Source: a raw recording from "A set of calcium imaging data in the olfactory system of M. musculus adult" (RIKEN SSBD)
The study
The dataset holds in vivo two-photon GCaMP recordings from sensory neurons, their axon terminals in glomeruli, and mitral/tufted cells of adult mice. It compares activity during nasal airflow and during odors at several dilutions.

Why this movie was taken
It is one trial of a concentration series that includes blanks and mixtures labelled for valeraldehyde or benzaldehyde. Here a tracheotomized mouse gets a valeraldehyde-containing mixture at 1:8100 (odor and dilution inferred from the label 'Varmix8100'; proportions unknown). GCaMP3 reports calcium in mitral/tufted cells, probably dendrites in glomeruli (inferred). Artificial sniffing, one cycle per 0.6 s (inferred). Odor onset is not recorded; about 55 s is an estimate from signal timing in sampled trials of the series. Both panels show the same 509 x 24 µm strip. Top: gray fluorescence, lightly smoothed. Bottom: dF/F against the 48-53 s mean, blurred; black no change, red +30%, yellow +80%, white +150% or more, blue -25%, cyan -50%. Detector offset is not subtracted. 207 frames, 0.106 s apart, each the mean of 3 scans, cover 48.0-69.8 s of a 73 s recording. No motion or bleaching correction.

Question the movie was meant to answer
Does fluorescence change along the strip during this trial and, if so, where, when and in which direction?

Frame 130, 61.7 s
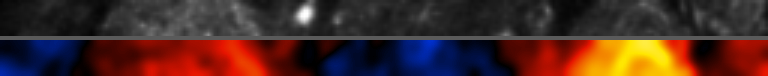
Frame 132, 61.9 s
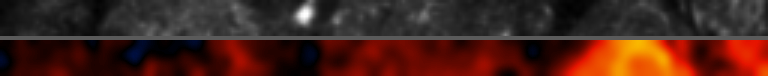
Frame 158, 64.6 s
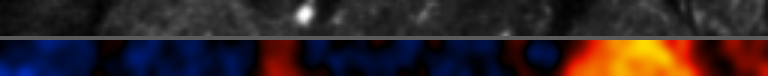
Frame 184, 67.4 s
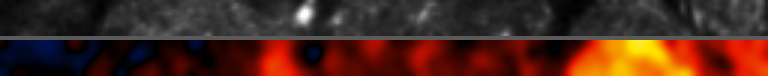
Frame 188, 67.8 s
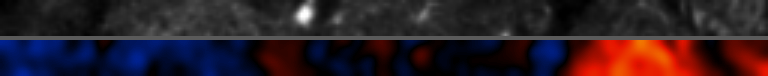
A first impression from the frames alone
One glomerulus keeps firing with each sniff for almost 8 s after an equally strong responder has gone silent. Frames and notes: both glomeruli more than double their GCaMP3 signal from 55.3 s. The broad one is at baseline near 62 s. The dim one still averages about +30-45% in its last sniff, with pulses every 0.6 s. Established: calcium clearance and GCaMP3 decay take much less than 8 s, so renewed entry is needed. Inference: its receptor may have higher affinity and follow residual odor, or local excitation may prolong its output. Per the notes, one blank lacks this tail and stronger trials repeat it.

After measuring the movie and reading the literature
One smell unit responds long after its neighbour
After a weak smell apparently ended, one unit in a mouse's smell centre kept pulsing with each artificial sniff for almost eight seconds, while another that had brightened by a similar proportion was back at its starting level; leftover odor is the likeliest reason but was not measured.

The cause is untested: no odor sensor, valve trace or receptor-axon recording exists in this dataset excerpt. What is seen follows, all from one mouse and single trials.

Two glomerular territories brighten by the same fraction in a weak valeraldehyde-containing mixture, +118% (broad) and +116% (dim). Near 62 s, when the odor epoch apparently ends, broad returns to its pre-odor mean. Dim is still +66%, declines with a time constant of about 10 s, and is +36% in its last cycle. Its pulses are as large as during odor and about three times pre-odor size, and the signal falls and rises within each cycle. This needs renewed calcium entry, not slow indicator.

The first reader's observation is real, but three phrases must be narrowed. Broad is at baseline, not silent. The equality is only fractional; broad's absolute change is twice dim's. Other areas have smaller tails.

The dim tail occurs in 4 of 4 odor movies and 0 of 1 blank, in 10 of 10 late cycles each time. Dim outlasting broad occurs in only 2 of 4; at 1:300 and 1:900 broad also has a tail. At 1:300 broad collapses during odor and rebounds afterwards. The contrast therefore depends on the stimulus and is not a fixed property of the pair.

Averaging, blur and the missing offset change the size but not the existence of the tail; the gray panel shows it independently. Drift is at most 0.14 um here. It reaches 0.52 um in the benzaldehyde movie, whose tail is correspondingly less secure.

Residual odor declining over seconds is the likeliest account (about 55%, inference): broad's tail shrinks in order with dilution. Two measurements go against its simplest form. Dim's tail is not graded over a 27-fold dilution, and dim's odor response is largest at the weakest dilution. Circuit persistence (about 25%) stays open. Pulse phase in the tail lies near the pre-odor phase, which fits both weak odor and airflow pacing, and the blank shifts partly too.

Slow, glomerulus-specific offsets are already known: PMC8059884 describes them for glutamate input to mitral/tufted dendrites, and PMC13066794 finds odor information lasting 50 s in mitral/tufted glomeruli. The record reports no such result; the source paper could not be read. What is left is a clean paired example and one loose end, the dim tail's insensitivity to dilution.

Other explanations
1. Circuit persistence or lasting gain change in the dim glomerulus, with sniff airflow pacing it: about 25%. For: tail size insensitive to dilution; pulses about three times pre-odor size; tail phase like pre-odor phase. Against: broad's dilution-ordered tail looks like continuing stimulus. Not separable here.
2. Broad held down by inhibition or adaptation while odor still reaches both: about 12% as the main cause at 1:8100. It probably matters at benzaldehyde 1:100, where broad falls to about -14% during odor and its pulses shrink. Against at 1:8100: broad keeps sniff pulses slightly above pre-odor size.
3. A persistent metabolite (aldehyde to acid) drives dim: about 5%. In PMC13684750 metabolite signals are slow and weakly sniff-modulated; here dim and broad cross threshold in the same frame in 3 of 4 odor movies and dim pulses strongly. In the benzaldehyde movie dim lags broad by one frame, which does not exclude it.
4. Slow indicator or calcium clearance alone: rejected by rise and fall each cycle and the climb after 62 s.
5. Focus change, bleaching or airflow artefact: about 3%. Lateral registration and reference soma are stable here; the blank has no tail. In the blank all responding areas rise about 35% at 55-61.5 s (airflow, valve or contamination), which inflates odor-epoch values but ends before the tail. Axial shift could not be tested directly.

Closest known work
Nearest opened: PMC8059884 (passages). Glutamate input to mitral/tufted dendrites includes 'prolonged increases that returned slowly to baseline after odorant offset', and patterns differ between glomeruli for one odorant. Same: glomerulus-specific slow offset. Differs: glutamate not calcium, 2-4 s odors. Left as new: only the paired dilution comparison, where broad's tail vanishes at the weakest dilution and dim's does not.
PMC13066794 (passages): mitral/tufted glomeruli in mouse keep odor-specific activity through a 50 s interval. Differs: OFF patterns anticorrelated with ON, fixed concentrations.
PMC13684750 (preprint, passages): nasal metabolism of aldehydes and esters gives delayed, weakly modulated glomerular signals. Differs: timing within sniffs.
PMC3578271 (passages): transient OFF responses in juxtaglomerular cells.
PMC4585128 (passages): mitral/tufted glomeruli habituate after 30 s odor.
PMC5960692 (search opening only): odor-specific post-stimulus calcium in flies.
Not read: Patterson 2013 (PMC3761593, not in collection) and Matsumoto 2009 (searched, not returned), known from the PMC8059884 reference list; their titles describe an odor afterimage and persistent mitral discharge.

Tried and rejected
Lateral drift, frame repeats, saturation, blank-type airflow transient and pure indicator decay as sole causes. Raised starting brightness from earlier trials: dim baseline 0.038-0.042 in all five movies. Averaging of 3 scans, the 4 um blur and missing offset subtraction: they smooth pulses and scale dF/F but cannot create an odor-only 8 s tail, and the unblurred gray panel shows it too (+119% at 68-69.8 s against 0% in the blank; gray percentages inflated by display black level). The excerpt ends at 69.8 s, so total tail duration is unknown. Free-frequency phases in a check were unstable and are not used. A guessed 1:2700 trial is not in the list. Axial focus could not be tested.

